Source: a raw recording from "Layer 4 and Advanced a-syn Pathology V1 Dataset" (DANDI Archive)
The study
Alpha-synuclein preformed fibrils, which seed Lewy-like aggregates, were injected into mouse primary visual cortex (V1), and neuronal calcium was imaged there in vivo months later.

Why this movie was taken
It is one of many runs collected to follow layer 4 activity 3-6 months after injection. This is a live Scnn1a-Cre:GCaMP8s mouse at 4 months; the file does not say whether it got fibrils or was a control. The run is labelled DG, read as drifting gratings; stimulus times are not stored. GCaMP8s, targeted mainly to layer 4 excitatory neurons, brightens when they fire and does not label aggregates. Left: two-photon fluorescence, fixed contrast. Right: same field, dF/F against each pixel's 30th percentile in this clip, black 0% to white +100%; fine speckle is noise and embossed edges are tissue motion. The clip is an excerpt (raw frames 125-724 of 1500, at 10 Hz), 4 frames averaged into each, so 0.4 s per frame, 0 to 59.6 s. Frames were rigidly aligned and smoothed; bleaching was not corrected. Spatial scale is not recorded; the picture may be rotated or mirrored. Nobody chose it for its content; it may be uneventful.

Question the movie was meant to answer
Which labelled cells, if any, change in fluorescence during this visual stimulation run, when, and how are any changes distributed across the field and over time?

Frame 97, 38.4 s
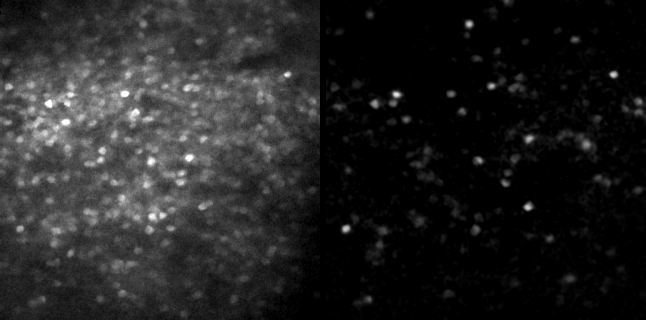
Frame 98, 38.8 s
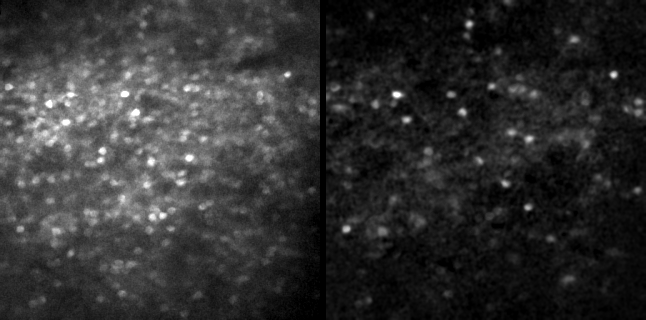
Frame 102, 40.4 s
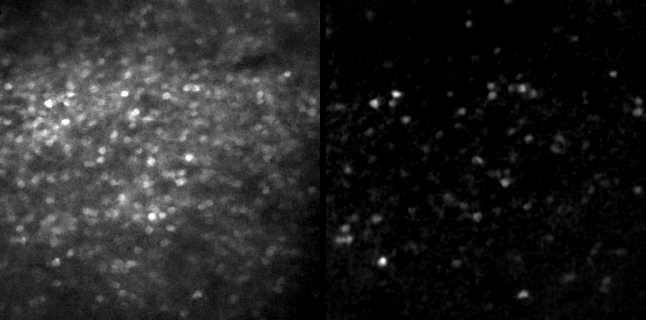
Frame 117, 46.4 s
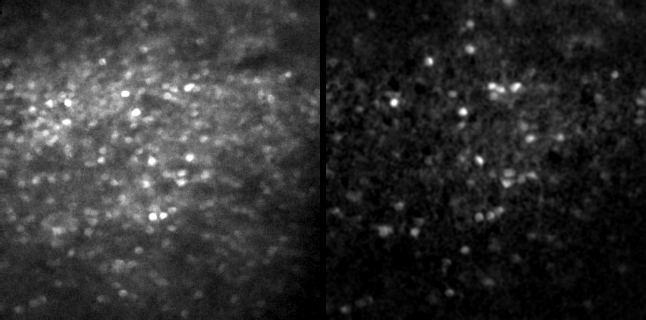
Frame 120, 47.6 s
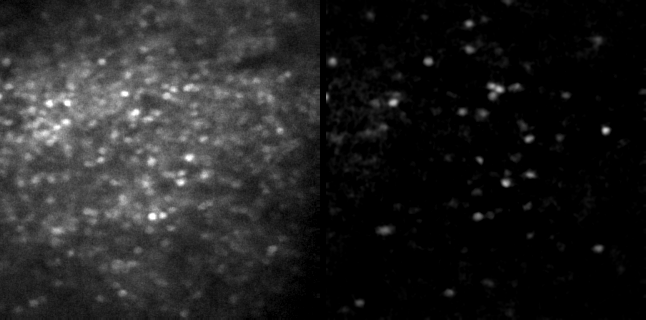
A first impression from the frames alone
A cohort near baseline for the first half minute stays raised from about 38-42 s to the end. Frames: many of the same somata are above baseline at 42.4, 46.4, 52.4, 57.2 and 59.6 s with bursts on top, and the count of clearly active cells grows from about 7 to about 17. Knowledge: GCaMP8s decays too fast for one burst to hold a cell up this long. Inference: a lasting change of brain state or stimulus may favour this set. A simple step in focal plane should also leave a matching cohort steadily raised before 38 s, because each pixel's 30th-percentile baseline would fall in the later, dimmer state for cells leaving focus. The first 10 s show few such cells. This asymmetry weakens a pure focus explanation but does not exclude it, since some resting somata do change contrast.

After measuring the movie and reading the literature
A few cells stay active for twenty seconds
Ten of 245 nerve cells in a mouse's visual cortex, most of them from about 37 s, went from near rest to raised calcium that lasted to the end of the clip; focus drift does not readily explain it but is not excluded, and since other groups of cells also come and go, it is probably one turn in a shifting set of active cells.

Ten of 245 somata in one clip go from near rest to raised calcium, with floors that stay up over 40-60 s. Time-shuffled traces give 2.5 such cells on average and no more than 5 in 95% of shuffles. That is what is seen. What drives it is untested: there is no stimulus log, behaviour record, injection label or z-stack.

The stated form is too sharp. Chosen without using the step time, 13 cells qualify. Six cross in 37-41 s and the rest from 15 to 46 s, and the grouping is not significant (p = 0.07). The number of active cells does not climb from 7 to 17. More cells step up near 17 s than near 36 s, and some cells do the reverse. The late cohort stands out because it stays up, but the clip ends there.

Focus is the main rival and I cannot close it. Tissue structure drifts slowly throughout and is still moving at 37-40 s. Removing drift components over the whole clip removes all ten cells. That test has no power, because it also removes 84-94% of an artificial neural step placed at the same time. Two tests that can tell them apart favour real activity. Frames from 20-35 s with matching structure leave rises of 0.19-0.69 in 9 of 10 cells, beyond the 95th percentile (0.16) of other cells. The main drift component, fitted before 34 s, predicts 0.02 where 0.48 is seen; with two components, single-cell predictions are unstable. The difference image shows compact somata, not a changed background.

The reader's asymmetry argument holds in part: 13 late risers against 5 mirrored cells exceeds a stationary null (p = 0.003), though that null ignores drift. The lasting brain-state or stimulus change is undecided. Other cells and neuropil do not rise, which speaks against field-wide arousal. Neuropil cycles at about 4 s in four of five DG clips and not in the spontaneous run; if that is the stimulus, one grating cannot explain a rise over five cycles, but grouped gratings could.

Two of five other movies show a late excess, one with a focus excursion, and three do not, including the same mouse in the same month. No source paper was found. Ensembles in L2/3 visual cortex (PMC8376248) and on/off cells in slices (PMC5766587) are the nearest results I opened. I take this as a probably genuine, ordinary instance of slow turnover among active cells, in one clip.

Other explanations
1. Focal drift as main cause: about 0.2. For: drift is present and still moving at 37-40 s, linear and PC regressions are collinear with the rise, one of 10 cells fails the matched test, and the linear prediction correlates weakly with change in non-cohort cells (r 0.29). Against: matched frames, out-of-sample main component (its correlation in other cells is -0.5, so it predicts their change badly too), flat background, and mixed signs in the cohort at the 49.2 s excursion (-0.47 to +0.74).
2. Arousal or running acting field-wide: about 0.07. Against: other cells average 0.075 then 0.054, neuropil 274 then 269. PMC5030095 finds about 47% of L2/3 excitatory cells running-responsive under gratings, with layer 4 not significantly different, against 10 of 245 here. A state signal to a subset stays open, with no behaviour record.
3. Stimulus cause (within the best explanation, about 0.2 of it): neuropil peaks near 4 s in 4 of 5 DG clips and not in the spontaneous run, so a roughly 4-s cycle is inferred. A 20-s rise spans about five cycles; one grating is not enough unless like gratings are blocked. Clear 4-s modulation in 2 of 7 core cells.
4. Fibril effect: about 0.02 and untestable, since injection is not recorded.
5. Selection and baseline: explains the sharpness of the stated step, not 10 raised floors against a null 95% of 5; remaining chance about 0.03.

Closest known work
Nearest opened: PMC8376248 (passages). Same: sparse co-active groups in awake mouse visual cortex, some lasting across sessions and some not, neurons correlated with locomotion. Differs: L2/3, groups defined by coactivity; no 20-s plateau in the passages read. Left as new: only an uncontrolled example, in layer 4-targeted cells, of a roughly 20-s raised floor in 10 of 245 cells.
PMC5766587 (passages): in isolated S1 slices some neurons turn on and off while ensemble activity stays sustained, with fluctuations up to tens of seconds. Differs: in vitro, S1, electrodes.
PMC5030095 (passages): running modulation of L2/3 and L4 V1 cells under gratings. Differs: broad, with running measured.
PMC8643497 (opened; my search words returned one Discussion passage plus references): cortical dysfunction nine months after striatal seeding. Differs: seeding site; no plateau cohort in what I read.
PMC10060165 (passages): jGCaMP8s half-decay about 0.2 s in a fly visual test.
PMC11015011 (abstract only, a check, not opened): onsembles and offsembles in visual cortex.

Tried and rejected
One-frame step: crossings spread over 15-46 s. Whole-clip drift regression: removes the cohort but also an injected neural step, so uninformative. Tight co-fluctuation: mean pair r 0.08, within random active groups (95% 0.114). Stimulus-locked cohort: phase consistency 0.56 in seven cells, not convincing. Fixed stimulus blocks: population-change spacing of about 8-12 s may come from the 8-s windows, and raw times do not align. Spatial clustering: depends on selection. Projection or excerpting: this is a single plane, not a projection. Averaging 4 frames (0.4 s) and resizing cannot make a 20-s rise. The excerpt start and end can: they set the 30th-percentile baseline of the right panel, censor duration, and a slow trend looks late-raised; I used the left panel with my own baseline. Registration was rigid, so axial and non-rigid motion remain. 0.1% of pixels saturate and some core peaks reach 254 of 255, so amplitudes may be clipped.

